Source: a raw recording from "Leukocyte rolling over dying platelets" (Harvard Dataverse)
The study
Leukocytes are perfused through flow chambers over surface-bound platelets, comparing dying with healthy platelet monolayers at flow rates giving different shear rates, to assess binding kinetics and interaction strength. The archive does not say which recordings have healthy or dying platelets, nor the species, leukocyte subtype or dye.

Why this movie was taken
It is recording 4 of 8 made in sequence in one 300 µm wide channel with shear stepped up from 100 to 1800 per second; this one is at 300 per second and starts 12 min after the first. The file is labelled 'spread', inferred to mean spread platelets and probably the healthy condition (not stated). Notes list 100 µg/ml fibrinogen, presumably the coating. Single panel: grey is TRITC fluorescence of labelled cells, taken to be leukocytes from their size; the platelets are not visible. Flow runs bottom to top (inferred). 40x objective, field 218 x 166 µm, no scale bar or printed clock. 301 frames, 1 s apart, 0 to 300 s; flow onset time is unknown. Exposure is 80 ms, so free-flowing cells can appear as streaks. Frames are downscaled, with one fixed contrast (gamma 0.75).

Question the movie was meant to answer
How do leukocytes behave over surface-bound platelets at this shear rate?

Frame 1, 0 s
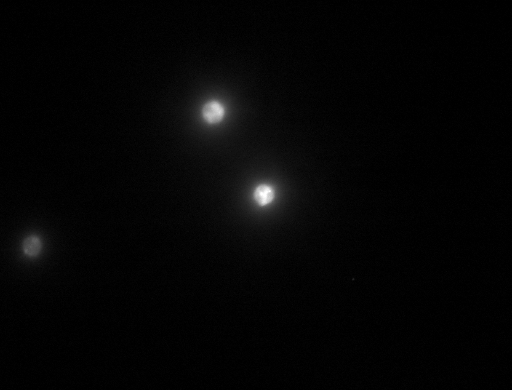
Leukocytes are being carried over a carpet of surface-bound platelets, where each cell that touches the carpet is caught between drag from the flow and the bonds it can form. In other work, activated platelets display P-selectin, which binds PSGL-1 on leukocytes fast enough to capture passing cells and let them roll. Chemokines and continued signalling can then activate the integrin Mac-1, which grips platelet GPIbα or fibrinogen and arrests the cell. The fibrinogen presumably coated here could also hold leukocytes wherever platelets leave gaps. The platelets are unlabelled, so the test is whether leukocytes skip, roll, stick or detach at 300 per second.

At the start, three well-separated labelled cells, about 8 to 10 µm across, appear to be interacting with the surface. A cell carried freely near the wall at this shear should move roughly 1 mm/s and smear over tens of micrometres during the exposure, yet these have crisp, round outlines, so they are probably tethered, if the flow is already on. One frame cannot separate slow rolling from firm arrest. Their round shape gives no sign of spreading or crawling. They may have bound during the earlier, lower-shear recordings. Their unequal brightness probably reflects dye loading, and the uneven interior of the brightest cell does not identify its subtype.

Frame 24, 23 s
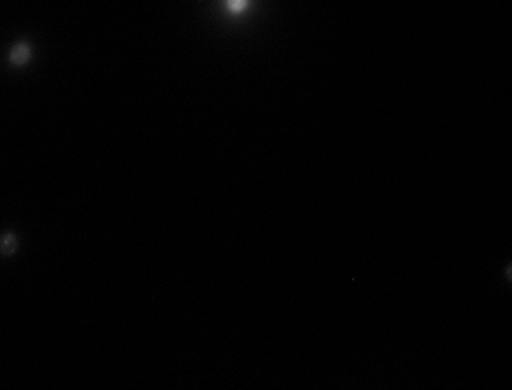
The leukocytes are rolling rather than arrested, and their shared travel shows that flow is on and runs in the inferred direction. The two cells tracked throughout each cover about 80 µm in 23 s, averaging roughly 3.5 µm/s, hundreds of times slower than the estimated free speed near the wall. Bright spots within the brightest cell keep rearranging, as expected if it turns over as it rolls.

Their pace is uneven and mostly not synchronised. The third cell jumps nearly 11 µm in one second at 8 s and soon leaves, while the other two hold near 3 µm/s. The brightest cell slows to about 2 µm/s from 12 to 17 s, just as the dim cell and a newcomer following near the same side burst at 15 to 16 s, the newcomer by about 18 µm in one second before settling near 3 to 4 µm/s. Such differences fit a small, fluctuating number of bonds breaking at each cell's rear as new ones form ahead, or patchy ligand underneath, rather than a change in flow. P-selectin and PSGL-1 are the likeliest pair, since integrin grip usually arrests cells, but neither is labelled.

In the last second both tracked cells jump 8 to 11 µm together and a cell at the opposite side moves about 7, but the newcomer only about 2, so a brief flow pulse is possible there. None stops or spreads.

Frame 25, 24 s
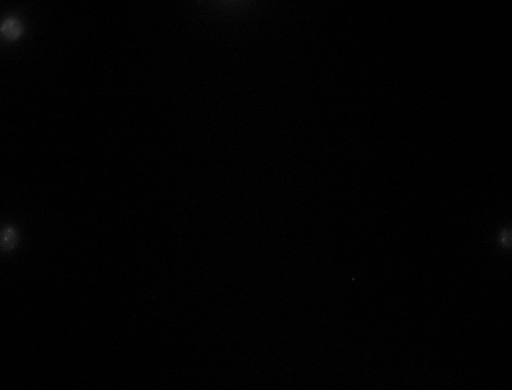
Leukocytes are still lurching forward over the platelets without being lost to the stream, so their grip is slipping faster than their usual rolling pace. The dim cell nearest the exit, which had already jumped about 8 µm in the second before, advances about 11 µm more, and the one at the opposite side about 15 µm, against roughly 3 µm for the leukocyte midway along the first side. That mismatch rules out a simple shift of the whole field. The brightest leukocyte passes out downstream straight after its own jump, leaving only its glow, so its later fate is unknown.

At the estimated free speed, full release would cover 15 µm in roughly 15 ms. Each jump could therefore be a brief loss of tethers followed by recapture, or simply faster rolling on fewer bonds; one-second sampling cannot separate these. Several cells speeding up over the same two seconds leaves room for a flow pulse or a skipped frame, though the cell that hardly responded argues against either alone; it probably had more bonds or denser ligand beneath it.

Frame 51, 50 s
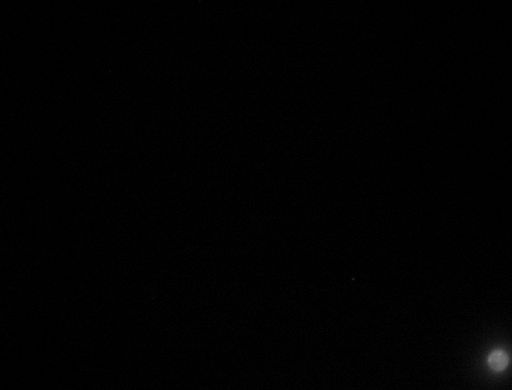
Leukocytes keep rolling across the platelets without arresting, and their grip differs from cell to cell and from second to second. The dim cell nearest the exit, after its lurch, averages about 3 µm/s until it reaches the downstream edge at 28 s, so its tethers slipped only briefly. The leukocyte behind it also averages about 3 µm/s until 35 s, apart from a 9 µm jump at 28 s, then loses its grip for longer and covers about 48 µm in 4 s. The one on the opposite side moves about 34 µm in 4 s and then averages some 12 µm/s to 33 s, with two single-second jumps of 18 to 19 µm. Their long bursts come at different times, which argues against a lasting change in flow and for different bond numbers or ligand density.

Free cells smear across the whole field at 28 and 39 s, moving at least 2 mm/s. Their blur suggests they are travelling above the surface, out of bonding reach.

By 46 s those rollers have gone from view, leaving no stuck cells. A new, bright leukocyte then creeps in at only 1 to 2 µm/s, still round, probably held by more bonds.

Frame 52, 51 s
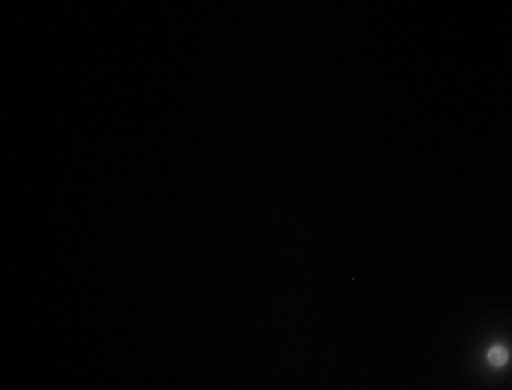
The bright leukocyte near the upstream edge is still rolling slowly and has not arrested. It moves about 1.7 µm downstream in this second, while a tiny fixed speck nearby stays put, so the movement belongs to the cell and not to the stage. That matches its earlier creep and is roughly half the pace of the first rollers, which fits a grip in which bonds at the rear break only slightly faster than new ones form ahead.

A bright spot inside the cell, if it is the same one in both frames, advances less than the cell's outline does. A mark on the side facing the platelets would lag like this in a turning cell, so it weakly favours rolling over sliding, although internal rearrangement is possible. The cell stays round, with no visible spreading that would suggest firm integrin-mediated adhesion. No other leukocyte is captured in this second, and the speck is too small to be one.

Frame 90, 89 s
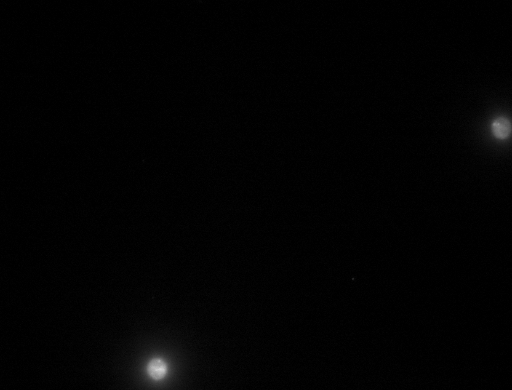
The bright leukocyte keeps rolling without arresting, and its grip loosens and tightens along the way. It covers about 97 µm in 38 s: from its earlier creep it speeds up to about 3 µm/s, with jumps of about 8 µm at 57 s and 7 µm at 65 s, averages near 4 µm/s around 70 s, slows to roughly 1 µm/s between 76 and 85 s, then recovers to 2 to 3 µm/s. Its earlier slowness was therefore temporary, not a fixed trait of a strongly binding cell.

The slowdown probably marks extra bonds or a ligand-rich patch of platelets. Brief integrin engagement is possible, but the recovery shows it did not become lasting arrest. The cell looks slightly elongated along the flow while slow, as drag against rear tethers could produce, though the edge of view may clip it. A bright flank spot swings from its downstream to its upstream side between 70 and 74 s as it advances about 13 µm, close to half a turn, which fits rolling.

A second leukocyte's glow grows at the upstream edge from 76 s before the cell enters, round, by 89 s. That gradual approach, at least 2 µm/s after 83 s, suggests capture farther upstream.

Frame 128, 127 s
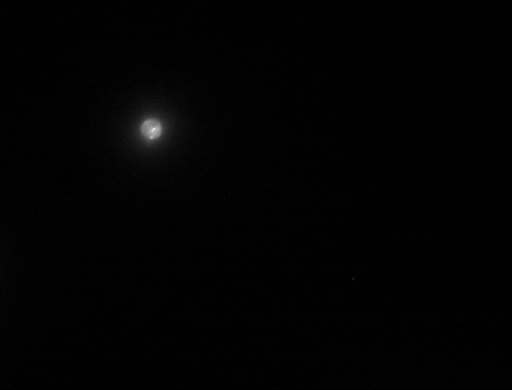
The leukocyte that entered at 89 s rolls over the platelets without arresting, and its grip loosens and tightens. It covers about 102 µm in 38 s, speeding up from roughly 2 to 4 µm/s by 102 s, braking to about 1 µm/s between 108 and 114 s, then recovering to 4 to 5 µm/s and jumping 7.5 µm in the last second. It stays close to round, and its bright spots keep rearranging, as in a turning cell. The brake probably reflects a few extra bonds or denser ligand; any integrin engagement was too brief or weak to hold it.

The earlier bright leukocyte, nearer the exit, does the opposite at first: it slows from about 3.8 to 1.7 µm/s while the newer one accelerates. This strengthens the case that local bonding sets each cell's overall pace. Even so, both take their longer steps in the same alternate seconds from 90 to 104 s, so a small ripple in the flow may be superimposed. The earlier cell then jumps about 14 µm in one second at 104 s and is gone by 106 s; whether it stayed bound is unknown.

Streaks running the field's length at 112 and 121 s are probably free cells passing above the focal plane, uncaptured. A weak glow shifting downstream along the side nearest the tracked cell may be another roller just out of view.

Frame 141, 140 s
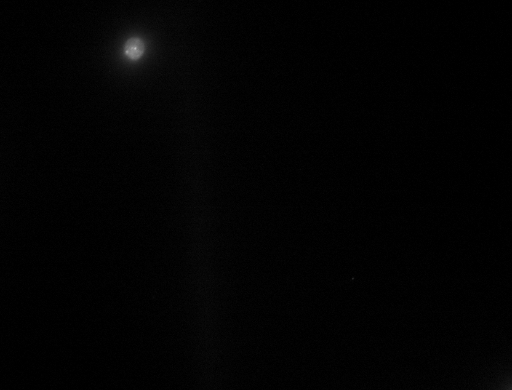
The bright leukocyte's grip on the platelets slips and then quickly catches again. It jumps about 14 µm in one second between 128 and 129 s, its longest step so far, then drops at once to about 1.5 µm/s until 138 s and begins to recover to about 2 µm/s. Several rear tethers probably failed close together before new bonds braked the cell. A brief release with recapture or a flow pulse remains possible, since no second tracked cell is in view; the fixed speck excludes a stage shift.

During the slip the cell also veers sideways by about 5 µm, more than the slight tilt of the free-cell streaks at 129 and 140 s would give. Off-centre tethers or uneven platelet ligand could steer it this way. Afterwards a bright spot along its flank drifts rearward within the outline, compatible with slow turning. The cell remains nearly round and does not arrest.

The two faint streaks are cells passing uncaptured, while a glow growing at the upstream corner from about 134 s probably marks another slow leukocyte approaching.

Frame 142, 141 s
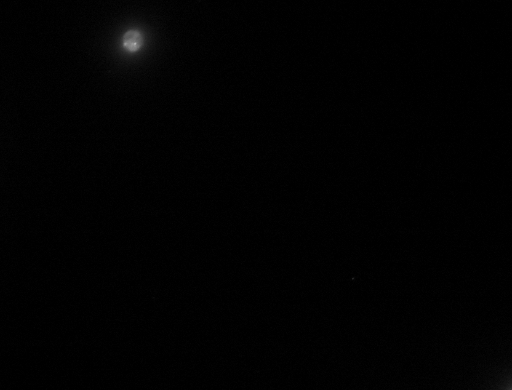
The bright leukocyte's grip on the platelets loosens again, and it speeds up to about 3.5 µm/s from about 2 µm/s. The fixed speck stays put, so the cell itself moved. This is well below the 14 µm slip at 129 s and within the cell's usual range, so ordinary bond turnover, or a small ripple in the flow, is enough to explain it. One second is too short to tell a lasting change from a brief fluctuation.

Inside the cell, the flank spot keeps pace with the outline, while a more central spot advances only about 2 µm. Rolling predicts this difference if the flank spot lies near the turning axis and the central one faces the platelets, although internal rearrangement could mimic it. The cell stays round, with no sign of arrest or spreading.

The free cell's streak has gone, so it was not captured in view. The upstream corner glow barely changes, and the leukocyte probably behind it has not yet entered.

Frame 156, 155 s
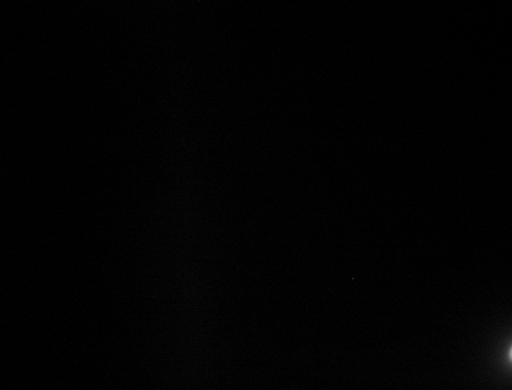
The bright leukocyte rolls out of view still bound to the platelets, never having arrested. It covers about 18 µm before crossing the downstream edge near 148 s, averaging roughly 2.5 µm/s, so its last speed-up was ordinary slow rolling and not the start of release. Since entering at 89 s it has crossed the field in about a minute, near 2.7 µm/s overall, despite its braking and its slip.

The leukocyte suspected behind the upstream corner glow now shows its edge along the side. It creeps in at about 1 µm/s or less and then moves at about 2 µm/s from 150 to 155 s, so its grip has loosened a little but it remains slowly held. Broad, field-long streaks at 150 and 155 s are free cells passing out of focus, probably beyond bonding reach; neither leaves a bound cell in view.

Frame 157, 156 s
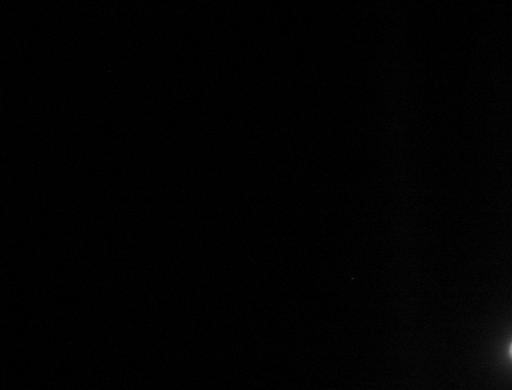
The leukocyte at the upstream side edge is still bound to the platelets and creeping slowly forward. Its clipped edge moves about 1.4 µm downstream in this second while the fixed speck stays put, somewhat less than its roughly 2 µm/s over the previous five seconds, so its grip is if anything tightening and release looks unlikely. The pace is about half the 2.7 µm/s average of the cell that just left. This would fit more bonds or denser ligand slowing its rear detachment, though most of the cell is hidden, so rolling cannot be told from sliding. Slightly less of its edge shows, which could be a small sideways drift or the cell turning.

The earlier free-cell streak has gone without leaving a bound cell. A very faint, field-long streak, in a different lane closer to the creeping cell, is probably another leukocyte passing out of focus. Leukocytes are therefore still arriving, but these two passed without visible capture, probably because they travelled too far above the platelets to bond.

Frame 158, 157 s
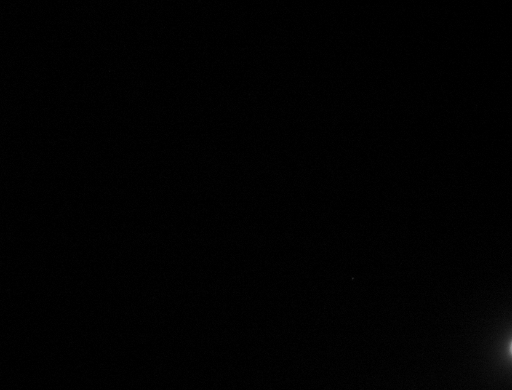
The leukocyte at the upstream side edge is still held by the platelets and creeping. Its clipped edge advances about another 1 µm downstream while the fixed speck stays put, so it has slowed a little further but has neither stalled into arrest nor slipped toward release. Such a slow pace is what bonds breaking at the rear and re-forming ahead would produce, with probably more of them, or denser ligand, than under the faster rollers.

Slightly less of its edge shows again, continuing the small loss of the previous second. It could be drifting gently out of view, or an uneven cell could be turning, although the change is near the limit of what so thin a sliver can show.

The faint streak has vanished without leaving a bound cell in view, so the leukocyte that probably made it passed uncaptured here. No new leukocyte binds in view.

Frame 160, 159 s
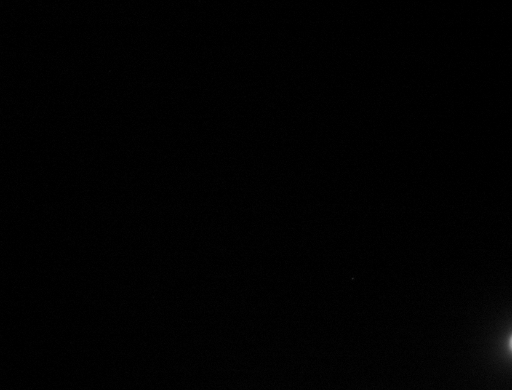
The leukocyte at the upstream side edge is still bound to the platelets and creeping. Its clipped edge moves roughly 2 µm downstream in two seconds while the fixed specks stay put, so it keeps its pace of about 1 µm/s without arresting or releasing. Bond breakage at its rear and renewal ahead therefore still appear nearly balanced, though the molecules involved cannot be seen. Slightly more of the cell shows by 159 s, reversing the earlier small loss; this back-and-forth fits a wobbling or turning uneven cell better than steady sideways drift.

A faint, diffuse glow also strengthens along the upstream edge, most clearly at 159 s, away from the creeping cell. It may come from another leukocyte approaching just out of view, as a similar glow preceded the roller that entered at 89 s. A free cell out of focus is also possible, because only a rise over the next seconds, followed by entry of a round cell, would show slow, bound motion. No new bound cell is in view yet.

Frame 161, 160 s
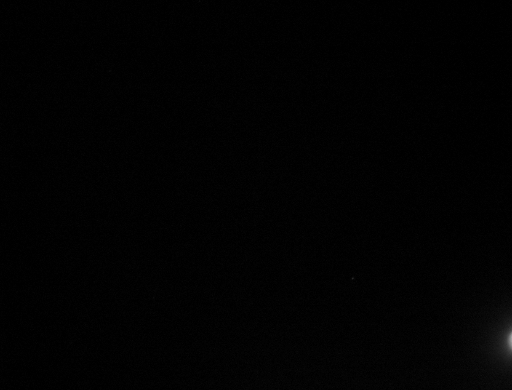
The leukocyte at the upstream side edge is still bound to the platelets and creeping. The middle of its clipped edge advances roughly 1.2 µm downstream in this second while the fixed speck stays put, so its grip is neither locking into arrest nor giving way. This adds to the case for rear bonds breaking only about as fast as new ones form ahead.

More of the cell shows again, by about half a micrometre, extending the gain seen by 159 s. Two gains in a row make the wobble-only reading less secure: the cell may be edging sideways into view, steered by off-centre tethers or uneven ligand, or turning so that a bulge or brighter part faces inward. The visible sliver is too thin to decide.

No round cell has entered beneath the faint upstream glow, so whether that glow comes from a bound roller remains open.

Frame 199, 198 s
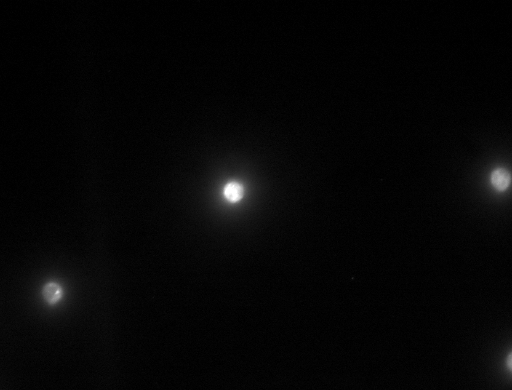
Several leukocytes now roll over the platelets together, each with its own loosening and tightening grip. The former creeper at the side edge slips about 12 µm in one second at 164 s, then is held again at about 1 to 1.5 µm/s. The bright one in mid-field, in view by 166 s, was probably the source of the earlier upstream glow. It reaches about 4 µm/s between 173 and 179 s while the side cell falls to about 0.6 µm/s. Between 185 and 192 s the ranking flips, with the side cell near 3 and the central one near 1.6 µm/s. Opposite changes under the same flow point to local bond number or ligand density, not flow pulses.

The side cell slows greatly but never arrests, and it has edged almost fully into view, so sideways drift, not wobble alone, explains its growing sliver. The central cell veers the same way, as does the slightly tilted free-cell streak at 198 s, so oblique flow probably contributes.

A dimmer leukocyte rolls in at about 1 µm/s, then jumps about 20 µm in one second at 196 s while its three neighbours move 0.1 to 2 µm, the clearest case yet of one cell losing its grip alone. It brakes to 4 to 6 µm/s. A fourth, at the upstream corner, creeps at only 0.2 to 1 µm/s. All fully visible cells remain round, without spreading.

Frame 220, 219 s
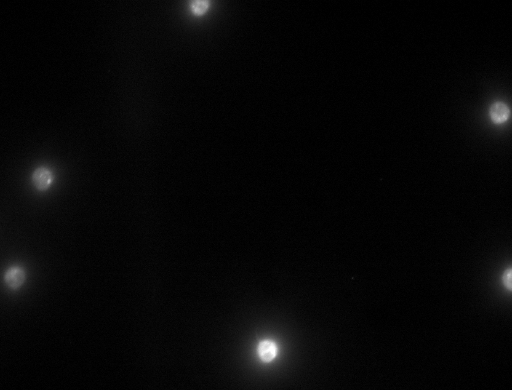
Six leukocytes now roll over the platelets together, the most seen so far, and each slips and catches mostly on its own schedule. The central cell jumps 7 and then 20 µm in the two seconds to 202 s while its neighbours move 0.3 to 3 µm, brakes to roughly 2 µm/s, jumps 15 µm at 213 s, then slows to about 1 µm/s at the exit. The upstream-corner cell instead surges by 10 and then 6 µm at 210 to 211 s. At 213 s a newcomer also jumps, by 10 µm, but the other three tracked cells move only 1 to 2.5 µm. Such mostly staggered bursts argue against flow pulses as their main cause; probably several tethers fail together before fresh bonds recapture the cell. A smaller effect is shared: from 195 to about 210 s the cells tend to take their longer steps in the same alternate seconds, as a faint ripple in the flow would produce.

The central cell drifts about 14 µm sideways, mostly during its bursts, while the side cell hardly drifts. Uniform oblique flow cannot explain it alone; uneven tethers or ligand probably contribute.

Two newcomers enter already rolling, the bright one preceded by a growing upstream glow, so both were probably captured farther upstream. The bright one trails a fine process downstream at 215 to 218 s. The higher count suggests clustered arrivals rather than accumulation, since no cell arrests or spreads.

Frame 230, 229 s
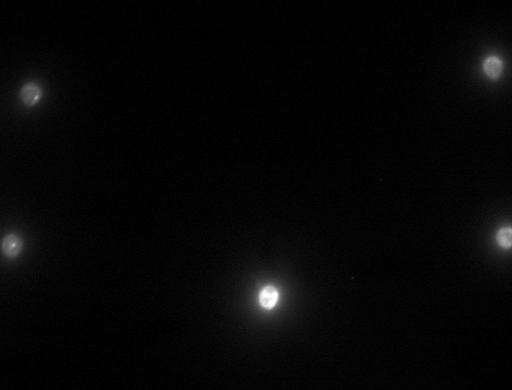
Five leukocytes keep rolling, and each loses and regains its grip on the platelets at a different moment. The dim cell near the downstream corner holds to 1 to 3 µm/s until 226 s, then jumps about 13 µm in one second and 9 µm in the next before braking below 2 µm/s. The clipped cell on the opposite side also surges by nearly 6 µm at 227 s, but the other three do not, so a flow pulse is unlikely to be the main cause.

The bright newcomer may show a slip in the making. While it creeps at about 1 µm/s, its upstream end tapers by 221 to 224 s, then rounds off by 226 s after an 11 µm advance. A loaded rear tether stretching the cell and then failing would explain this sequence, although an uneven cell turning could look similar. Just after the slip a fine process sticks out from its flank at 226 to 227 s and swings round to point downstream by 228 s. A freed tether streaming in the flow would do this; in other work broken rear tethers swing forward as slings, though in a tenth of a second and at higher shear stress (PMC4928115).

The cell at the exit is gone by 221 s, requiring at least 3 µm/s, so it probably slipped again; whether it stayed bound is unknown. With no cell arrested and no newcomer entering, the count falls, supporting clustered passage over accumulation.

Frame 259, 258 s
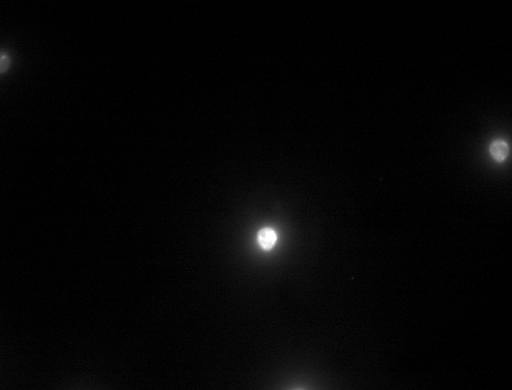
The remaining leukocytes still roll without arresting, and the bright central one shows the most legible cycle of tether loading and release so far. It slows from about 1 to 0.6 µm/s by 248 s while its upstream end draws into a point, then becomes nearly round by 258 s as it recovers to about 1.5 µm/s. Its repeat of the earlier taper supports a stretched rear tether that then fails, though bonds are not visible. The fine process stays on its downstream flank, shortening, until about 239 s, and at 252 to 256 s a projection stands on its upstream flank, roughly half a turn's travel later. If they are the same structure, the cell is truly rotating. In other work slings were described above 6 dyn/cm² (PMC4928115), about twice the stress expected here in thin buffer, so a loose membrane thread is as likely.

After 253 s the side cell nearest the fixed specks slows to about 0.4 µm/s while the dim cell opposite surges to about 6 µm/s, so local grip still outweighs any flow change. The two most downstream cells leave in jumps, one by 12 µm in a single second at 232 s, the other by 18 µm over two seconds to 237 s, with about 1 to 3 µm/s for much of the time between. A glow growing into a cell's edge upstream suggests one slow replacement, probably approaching at 1 to 2 µm/s; a fainter second glow is uncertain.

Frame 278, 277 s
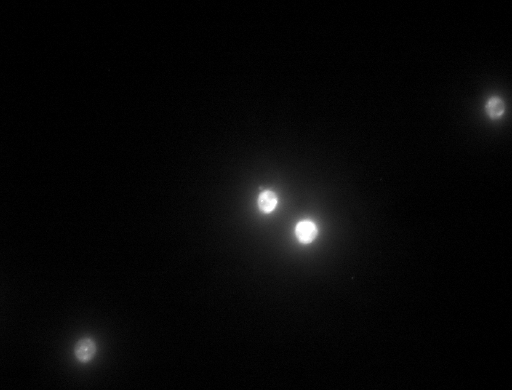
The leukocytes keep rolling without arresting, and two bright cells in neighbouring lanes show how differently the platelets can hold cells under the same flow. The central cell averages only about 0.8 µm/s. The bright newcomer, after its slow approach, speeds up to about 5 µm/s as it enters, slows to roughly 2, bursts to 9 or 10 µm/s at 269 to 270 s, then brakes to 2 to 3 µm/s. Its neighbour barely changes during that burst, so several of the newcomer's tethers probably failed together before others caught. It draws within about 20 µm of the central cell, with no contact. The fainter upstream glow was also a roller, a dim cell slowing from about 1.6 to below 1 µm/s. The far side cell recovers from 0.4 to 1.3 µm/s, and the clipped one leaves.

From about 272 s the cells share a fine rhythm, stepping farther in the same alternate seconds while the fixed speck does not move. A small ripple in the flow, as stepping pumps can produce, probably modulates all their bonds at once; uneven frame spacing is a weaker alternative. The central cell's longer step at 277 s belongs to this rhythm.

By about 275 s a small spot stands off the central cell's downstream flank. It could be a released tether swung forward, a bleb or attached debris.

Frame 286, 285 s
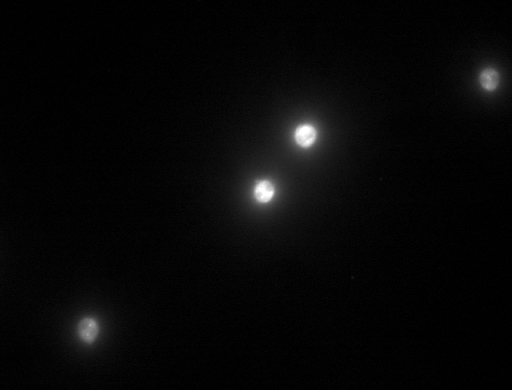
The platelets hold two neighbouring leukocytes very differently under the same flow. The bright newcomer covers about 41 µm in 8 s: it rolls at 1 to 2.5 µm/s until 280 s, jumps nearly 10 µm in one second, brakes to about 4 µm/s, then speeds up again to 8 to 10 µm/s. It passes the central cell with a gap of about 6 µm and no contact, while that cell keeps creeping at about 0.5 µm/s. The newcomer's bursts probably reflect clustered tether failure and rapid recapture; the central cell probably has more bonds or denser ligand.

The central cell does not creep evenly. It nearly stops in one second and moves about 1 µm in the next, and the far side cell and dim upstream cell take their longer steps in the same seconds. A shared ripple in the drag is the likeliest cause, and the tightly held cell shows it most strongly, as if its bonds give only when the pull rises.

The spot beside the central cell advances about 3 to 4 µm while the cell advances 4, which rules out surface-fixed debris and weakens the case for a sling anchored to platelets. A bleb or attached particle on a slowly turning cell fits better.

The far side cell and dim upstream cell average about 1.5 and 1 µm/s. The dim cell's upstream end tapers by 285 s, possibly under a loaded tether. None arrests.

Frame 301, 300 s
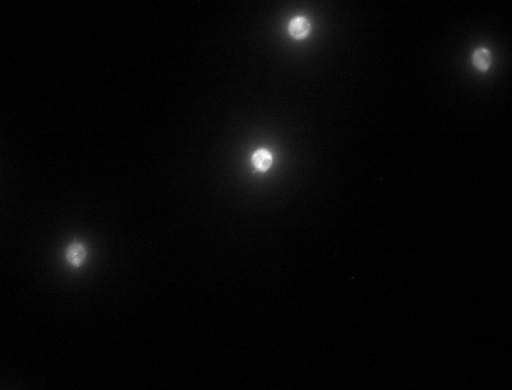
The platelets let the leukocytes roll without arresting to the end, and the central cell now gives the clearest sign of true rotation. Its flank spot swings from the downstream to the upstream side while the cell advances about 13 µm, close to the half-turn expected for a 9 µm cell rolling with little slip. The spot itself moves only about 3 to 4 µm, and barely at all after 296 s, as a bleb or particle turning past the platelets would. A trailing tether is now possible too, so the case against platelet anchoring weakens.

The dim cell's taper disappears as it surges, jumping 7 µm at 289 s and 6 µm at 292 s, and it then brakes below 1 µm/s by 297 s, again fitting a loaded tether that failed. The bright downstream cell makes its own jumps at 291 s, by 9 µm, and 293 s, and the central cell holds near 0.7 µm/s throughout, so the bursts do not coincide and a flow pulse is an unlikely main cause. The far side cell slows to 0.3 to 0.4 µm/s and elongates along the flow with a tapered upstream end, probably loading a tether; the recording ends before its release or arrest is settled.

